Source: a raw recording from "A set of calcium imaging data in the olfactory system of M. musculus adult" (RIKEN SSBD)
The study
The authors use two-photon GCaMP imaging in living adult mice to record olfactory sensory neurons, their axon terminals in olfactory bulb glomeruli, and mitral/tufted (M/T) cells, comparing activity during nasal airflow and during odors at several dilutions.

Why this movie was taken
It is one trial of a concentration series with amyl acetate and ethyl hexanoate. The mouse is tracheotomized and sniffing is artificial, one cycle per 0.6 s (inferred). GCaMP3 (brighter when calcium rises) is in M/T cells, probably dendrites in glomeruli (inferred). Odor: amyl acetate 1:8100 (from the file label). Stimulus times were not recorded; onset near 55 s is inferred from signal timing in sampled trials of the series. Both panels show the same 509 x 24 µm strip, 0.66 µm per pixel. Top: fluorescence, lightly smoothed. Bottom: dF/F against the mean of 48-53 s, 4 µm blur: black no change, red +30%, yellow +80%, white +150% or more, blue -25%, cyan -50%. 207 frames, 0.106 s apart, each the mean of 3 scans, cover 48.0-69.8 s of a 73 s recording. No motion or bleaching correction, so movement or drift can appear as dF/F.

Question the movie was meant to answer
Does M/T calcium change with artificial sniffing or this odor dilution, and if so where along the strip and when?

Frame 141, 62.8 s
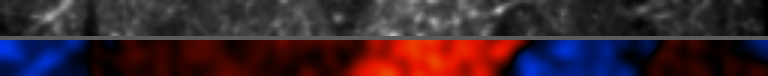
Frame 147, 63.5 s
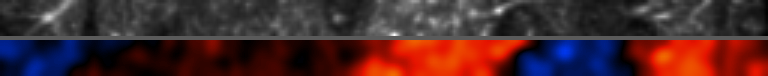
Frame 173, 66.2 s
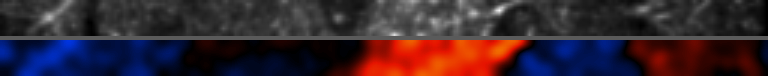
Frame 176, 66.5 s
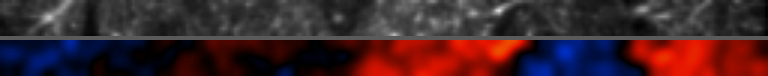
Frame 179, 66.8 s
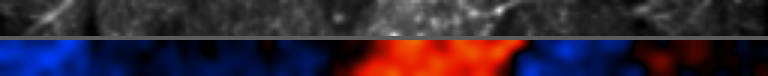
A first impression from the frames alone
After odor, one glomerular area re-emerges about half a sniff out of phase with its neighbors. Seen: before and during odor the broad patch peaks within about 0.1 s of its neighbors. From about 62.8 s to the end it peaks near 62.8, 63.3, 66.8, 68.0, 68.6-68.7 and 69.3 s, when the far end is at a trough, and it is low when the far end bursts. The alternation shows in the sampled pairs 66.5/66.8, 67.2, 68.0/68.4 s. Known: receptor affinity, flow direction and inhibition can all set sniff phase in M/T cells. Inference: a fixed receptor latency cannot explain a phase that changes within one trial. Residual odor reaching the epithelium in the outflow or no-flow part of the artificial sniff, a low-concentration latency shift, or delayed inhibition carving out the normal phase are candidates. My notes say the same shift follows amyl acetate 1:900 but not ethyl hexanoate.

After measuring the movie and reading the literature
After odor, one glomerular patch reverses its sniff rhythm
In one mouse, in both trials examined after the odor amyl acetate ended, a patch of the olfactory bulb that normally brightens with each sniff was instead dimmest at that moment, for up to 7 seconds, while tissue on both sides kept its usual timing; the cause was not tested.

Two limits first. There is no blank-air trial and no record of flow or odor in the nose, so the cause is untested. All data are one strip in one mouse, with two amyl acetate and three ethyl hexanoate trials.

Seen: before odor the whole strip follows artificial sniffing at 1.67 Hz, and the broad patch past the gap peaks within 0.1 s of its neighbors. During amyl acetate 1:8100 it rises about threefold and still brightens once per sniff. When odor ends it falls to baseline at 62.0 s, then re-emerges near 62.7 s on a plateau about 1.5 times baseline with its rhythm reversed. All 11 post-odor cycles are antiphase, against none of 19 before or during odor, while the tissue before the gap and the far end keep their phases within 2°. The count does not depend on how cycles are cut or on frame sampling. The four quadrants agree within 9° and movement is tiny and unchanged. Averaging, smoothing or excerpting would act on every patch and trial, so they do not explain it.

It repeats after 1:900, more weakly: 9 of 11 cycles, amplitude 0.06. There the next patch also reverses, in 8 of 11 cycles; after 1:8100 it does not. After ethyl hexanoate the broad patch reverses in 0 of 33 cycles.

Inferred: airflow seems to subtract from an ongoing drive. Lingering odor diluted by each clean-air pulse fits best. In 1:900 the second patch's reversal fades with its plateau, and equally raised ethyl hexanoate cycles in the broad patch never reverse (0 of 24). Against it, the far end has a plateau as high and never reverses (0 of 18), the broad patch's modulation does not shrink over 7 s, it goes silent before reversing, and the higher dose gives it the weaker reversal. Inhalation-locked inhibition remains a serious rival, though the patch's amplitude follows neither neighbor. A latency shift is less likely: ninefold dilution moves odor-period phase by about 3°, and the reversed phase drifts earlier; yet weak ethyl hexanoate does shift the far end by about 160°. Imaging sensory terminals with measured flow and odor would separate these.

The source paper, probably Iwata et al. 2017, could not be read. The nearest opened work (PMC6597857) reports suppression linked to clean-air inhalation and imperfect odor clearance. What remains new is the change of sign within a trial in a patch normally excited by airflow, within the limits of ten searches of open papers.

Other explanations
1. Inhalation-locked inhibition, or suppression of sensory neurons by airflow, cutting into post-odor tonic firing: about 31%. For: trough at the normal airflow peak, plateau raised at all phases, steady amplitude, clean-air-linked suppression known. Against: 0/24 similarly raised ethyl hexanoate cycles reverse; amplitude does not follow the tissue before the gap (r 0.06, 0.20) or the far end (r -0.37, -0.19; the far end halves, the patch does not). Dip and bump cannot be told apart: the deconvolved waveform is nearly symmetric.

2. Low-concentration latency, or residual odor arriving in the outflow or no-flow part: about 16%. For: during weak ethyl hexanoate 1:8100 the far end is at 106° against 304° before, so large delays do occur with weak drive. Against: ninefold dilution of amyl acetate moves the broad patch's odor-period phase by only about 3°; the reversed phase drifts earlier, not later.

3. Motion, focus, neuropil, plateau, averaging or display artefact: under 4%. Controls in checks. Subtracting the tissue trace leaves 183-184°, and the raw trace already shows the reversal.

4. Non-specific effect of the end of any stimulus: about 3%. Ethyl hexanoate trials show the strip-wide offset bump but 0/33 reversals in this patch.

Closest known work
Nearest opened: PMC6597857 (passages). Artificial inhalation, two-photon calcium imaging; some M/T cells show phasic suppression linked to clean-air inhalation, and small transients just after odor are put down to incomplete clearance. Same: both ingredients of the two leading explanations. Differs: 0.25 Hz inhalation; its example cell is suppressed in air and odor alike. Left as new: a patch normally excited by airflow changes sign after odor, within one trial.

PMC7378796 (opened): odor advances putative mitral firing (269 to 207 ms); early hyperpolarization in tufted cells. Modest, during odor, not a half-cycle reversal after it.

PMC8059884 (opened, passages): abstract says suppressive M/T responses nearly always accompany suppressed glutamate input. No post-odor phase reversal in passages read.

PMC6397952 (opened, passages): M/T cells coding concentration decrements in spike counts; not phase.

PMC4672005 (opened, passages): latency and amplitude change with concentration and adaptation; no post-odor reversal in passages read.

PMC13116878 (opened, passages): airflow-driven glomerular activity; cites Iwata 2017.

Iwata 2017: not openable, and the most likely place for a prior report.

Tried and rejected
Movement, sub-region effect and neuropil subtraction, plateau and window choice, frame subsampling, saturation and repeats. Far-end inhibition as sole cause. Waveform skew as a dip-or-bump test: uninformative. My own correction: by the left reference the far end looked antiphase in 7/11 cycles after ethyl hexanoate 1:8100, but against its own pre-odor phase it is 0-2/11, so that is not a reversal. During that odor it is about 160° from its own baseline, while the left reference itself is delayed by about 57°, so large phase shifts are not unique to amyl acetate.

